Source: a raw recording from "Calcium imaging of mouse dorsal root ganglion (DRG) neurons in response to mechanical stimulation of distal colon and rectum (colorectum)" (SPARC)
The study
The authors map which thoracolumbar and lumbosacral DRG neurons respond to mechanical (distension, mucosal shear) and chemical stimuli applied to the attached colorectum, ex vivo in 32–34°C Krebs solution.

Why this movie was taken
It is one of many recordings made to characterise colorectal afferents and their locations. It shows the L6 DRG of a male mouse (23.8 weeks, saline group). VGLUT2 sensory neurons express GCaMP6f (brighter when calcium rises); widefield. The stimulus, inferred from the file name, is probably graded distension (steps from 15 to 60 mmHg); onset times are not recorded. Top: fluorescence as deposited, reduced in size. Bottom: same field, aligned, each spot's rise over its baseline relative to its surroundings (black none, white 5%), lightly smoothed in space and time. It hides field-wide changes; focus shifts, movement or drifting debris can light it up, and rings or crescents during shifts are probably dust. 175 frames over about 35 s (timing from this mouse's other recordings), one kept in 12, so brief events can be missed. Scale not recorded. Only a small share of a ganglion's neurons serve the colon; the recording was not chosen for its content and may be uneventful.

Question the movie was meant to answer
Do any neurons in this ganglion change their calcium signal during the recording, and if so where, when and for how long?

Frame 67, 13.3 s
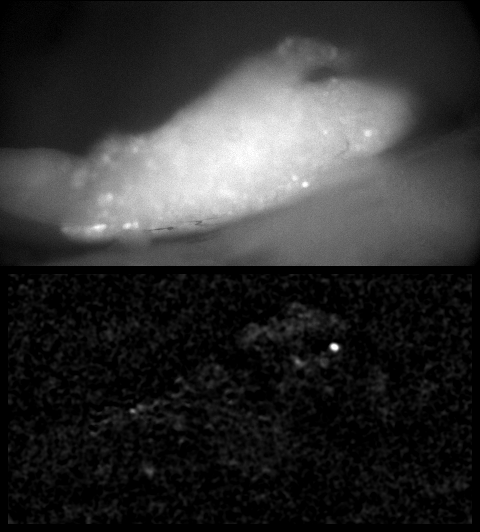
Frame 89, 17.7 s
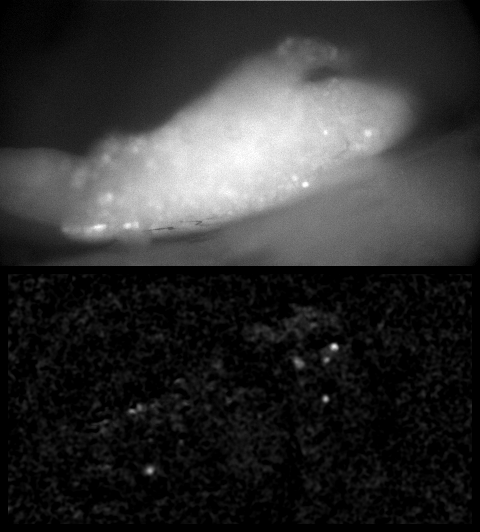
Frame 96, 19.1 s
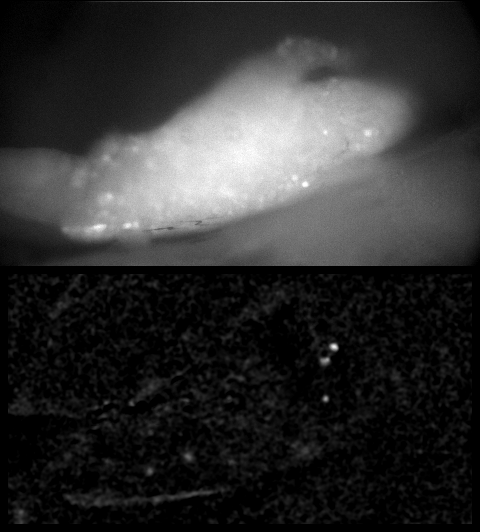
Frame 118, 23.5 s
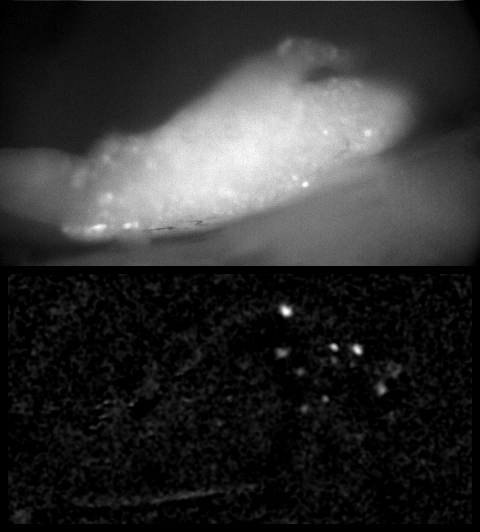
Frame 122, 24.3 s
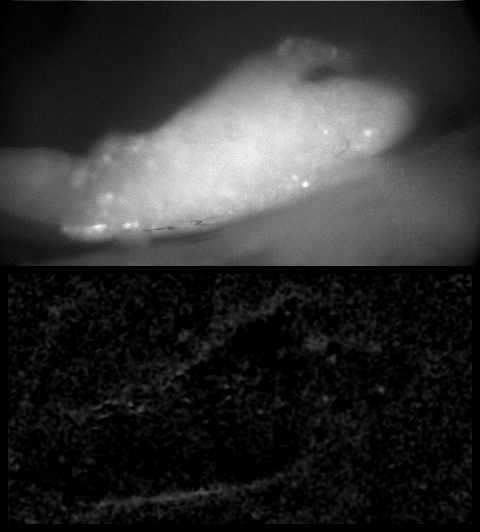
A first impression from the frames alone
A second, late surge inside individual spells, shared by several neurons. Seen: about 3.5-4.5 s into three of the four spells, cells rise or refire together. The patch recovers at 9.7 s as the upper soma peaks. At 22.1-22.9 s the upper soma refires, the lobe cell switches on and the soma beside the upper margin is strong. At 29-30 s the tip cell, its inner neighbour and the patch soma peak. No separate displacement was noted at these times. Inference: a shared event within the step, such as a reflex or myogenic colonic contraction against the distending load, or a slow pressure rise, could drive it. Coincidence among adapting cells is possible.

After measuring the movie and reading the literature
Late firing within steps: real, not clearly shared
While a mouse colon was inflated in 5-second steps, some sensory neurons switched on or fired again only several seconds into a step; these late rises are real signals, but they were no better synchronised between cells than independent timing would give, and why they come late is untested.

The tests that would establish a cause, a pressure trace and a muscle block, do not exist for this recording. The test that could be made, whether late rises coincide between cells, came out against the claim.

The movie shows an L6 ganglion while the attached colon is distended. Changes in the authors' own image alignment mark four episodes of about 5 s, fitting the published steps of 15, 30, 45 and 60 mmHg; rising order is inferred.

Late rises are there. In step 1 the patch soma fires, sags and refires at 3.2 s while the upper soma recovers. In step 3 the lobe cell, tip neighbour, upper-margin cell and upper soma, 4 of 14 measured somata, rise between 3.4 and 4.0 s. In step 4 the patch soma refires at 4.4 s. Part of the description fails: in step 4 the tip and inner cells ramp from about 2.3 s, and the tip neighbour is already falling.

Processing is an unlikely source. I used the raw panel, which has neither the lower panel's temporal smoothing nor its 5% ceiling; unregistered traces agree, and 0 of 254 control spots rise in the three windows. Maximum projection only helped choose cells. Keeping one frame in 12 limits timing to 0.2 s and cannot create rises lasting a second, though it could hide brief ones. The stack was pre-aligned, and two small alignment jumps precede the step-3 rises without coinciding with them.

Sharing is not supported. Clustering exceeds chance in 0 of 4 steps, nor in any of nine parameter choices (combined p 0.087–0.683), whereas the shuffle test detects step-onset synchrony and a planted surge in 5 of 11 cells. Three other distension movies show late rises but no excess clustering in 10 steps. With so few cells, one real event in step 3 remains possible.

I also tested my own alternative, that cells join sooner as pressure rises. Across four movies latency shortened in 16 step pairs and lengthened in 13, so it is not general. The upper-margin cell is late, then prompt, in 2 of 4 distension movies. Against reading it as a high-threshold sensor, its latency lengthened between two steps of Lyr1_3, and it rose 11.6% in the shear movie long after the stimulus.

What remains is that individual afferents adapt, recover or start at differing times within a step. Nearest is PMC6513768, which describes high-threshold afferents under the same steps but, in the passages read, no timing within them. The bath of 2021 lists no nifedipine, so contraction is untested, not excluded.

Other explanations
(1) Discrete shared event in step 3, such as a reflex or myogenic contraction: about 15%. For: 4 of 14 somata at f111–114; nifedipine is not listed in the 2021 Krebs but was in the 2019 Krebs. Against: p=0.23–1.0 for step 3; absent in steps 1, 2 and 4; no tissue jerk at the rises; three cells rose earlier.
(2) Shared slow increase in pressure or wall strain, each cell crossing its own threshold: about 15%. For: in main, 4 cells late in step 3 (upper margin, lobe, tip neighbour, patch-left) were prompt in step 4 (0.4–0.8 s). Against: upper soma (0.4 to 1.2 s) and tip (2.0 to 2.2 s) did not shorten; 16 versus 13 pairs overall.
(3) Ongoing firing unrelated to the stimulus: about 7%. For: cells at (150,205) and (325,133) fluctuate without regard to steps; upper-margin cell in shear movie. Against: most late risers fall at step end.
(4) Motion, focus or processing: about 3%. For: jumps at f106 and f108, pre-aligned stack. Against: 0 of 254 control spots; fixed soma positions.

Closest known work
PMC6513768 (opened): nearest. Same laboratory, L6 GCaMP6f, same 5-s steps; high-threshold muscular afferents (18.2% of L6 colorectal afferents) answer only higher pressures. Differs: nifedipine and indomethacin in bath; latency within a step and synchrony not reported in passages read. New here: only the description of late rises and the negative coincidence test.
PMC3791392 (opened): maintained stretch gives maintained firing of mouse rectal afferent endings under nifedipine and hexamethonium, so maintained firing needs no contraction. Differs: endings, not somata; no step latencies.
PMC7991386 (opened): source paper; same method, no timing analysis found.
PMC4630284 (not opened): rapidly to ultra-slowly adapting enteric neurons; lead only.
PMC7418536 (not opened): neurogenic colonic motor complexes in mouse; lead for rival 1 only.

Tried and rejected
Alignment jumps as cause: not coincident with rises, null spots silent. Residual displacement as a record of contraction: unusable, stack pre-aligned. Coincidence by two statistics and nine parameter choices: never p<0.05. Latency shared across steps: p=0.26, 0.72. Clustering elsewhere: 0 of 10 steps. General shortening of latency with step, my own first explanation: 16 versus 13, rejected. Searches found nothing closer. Not possible here: pressure trace, muscle block, full frame rate. Limits: cells chosen by eye or from maximum projections of responders, which favours active cells; one mouse; cells shared between movies are not independent.

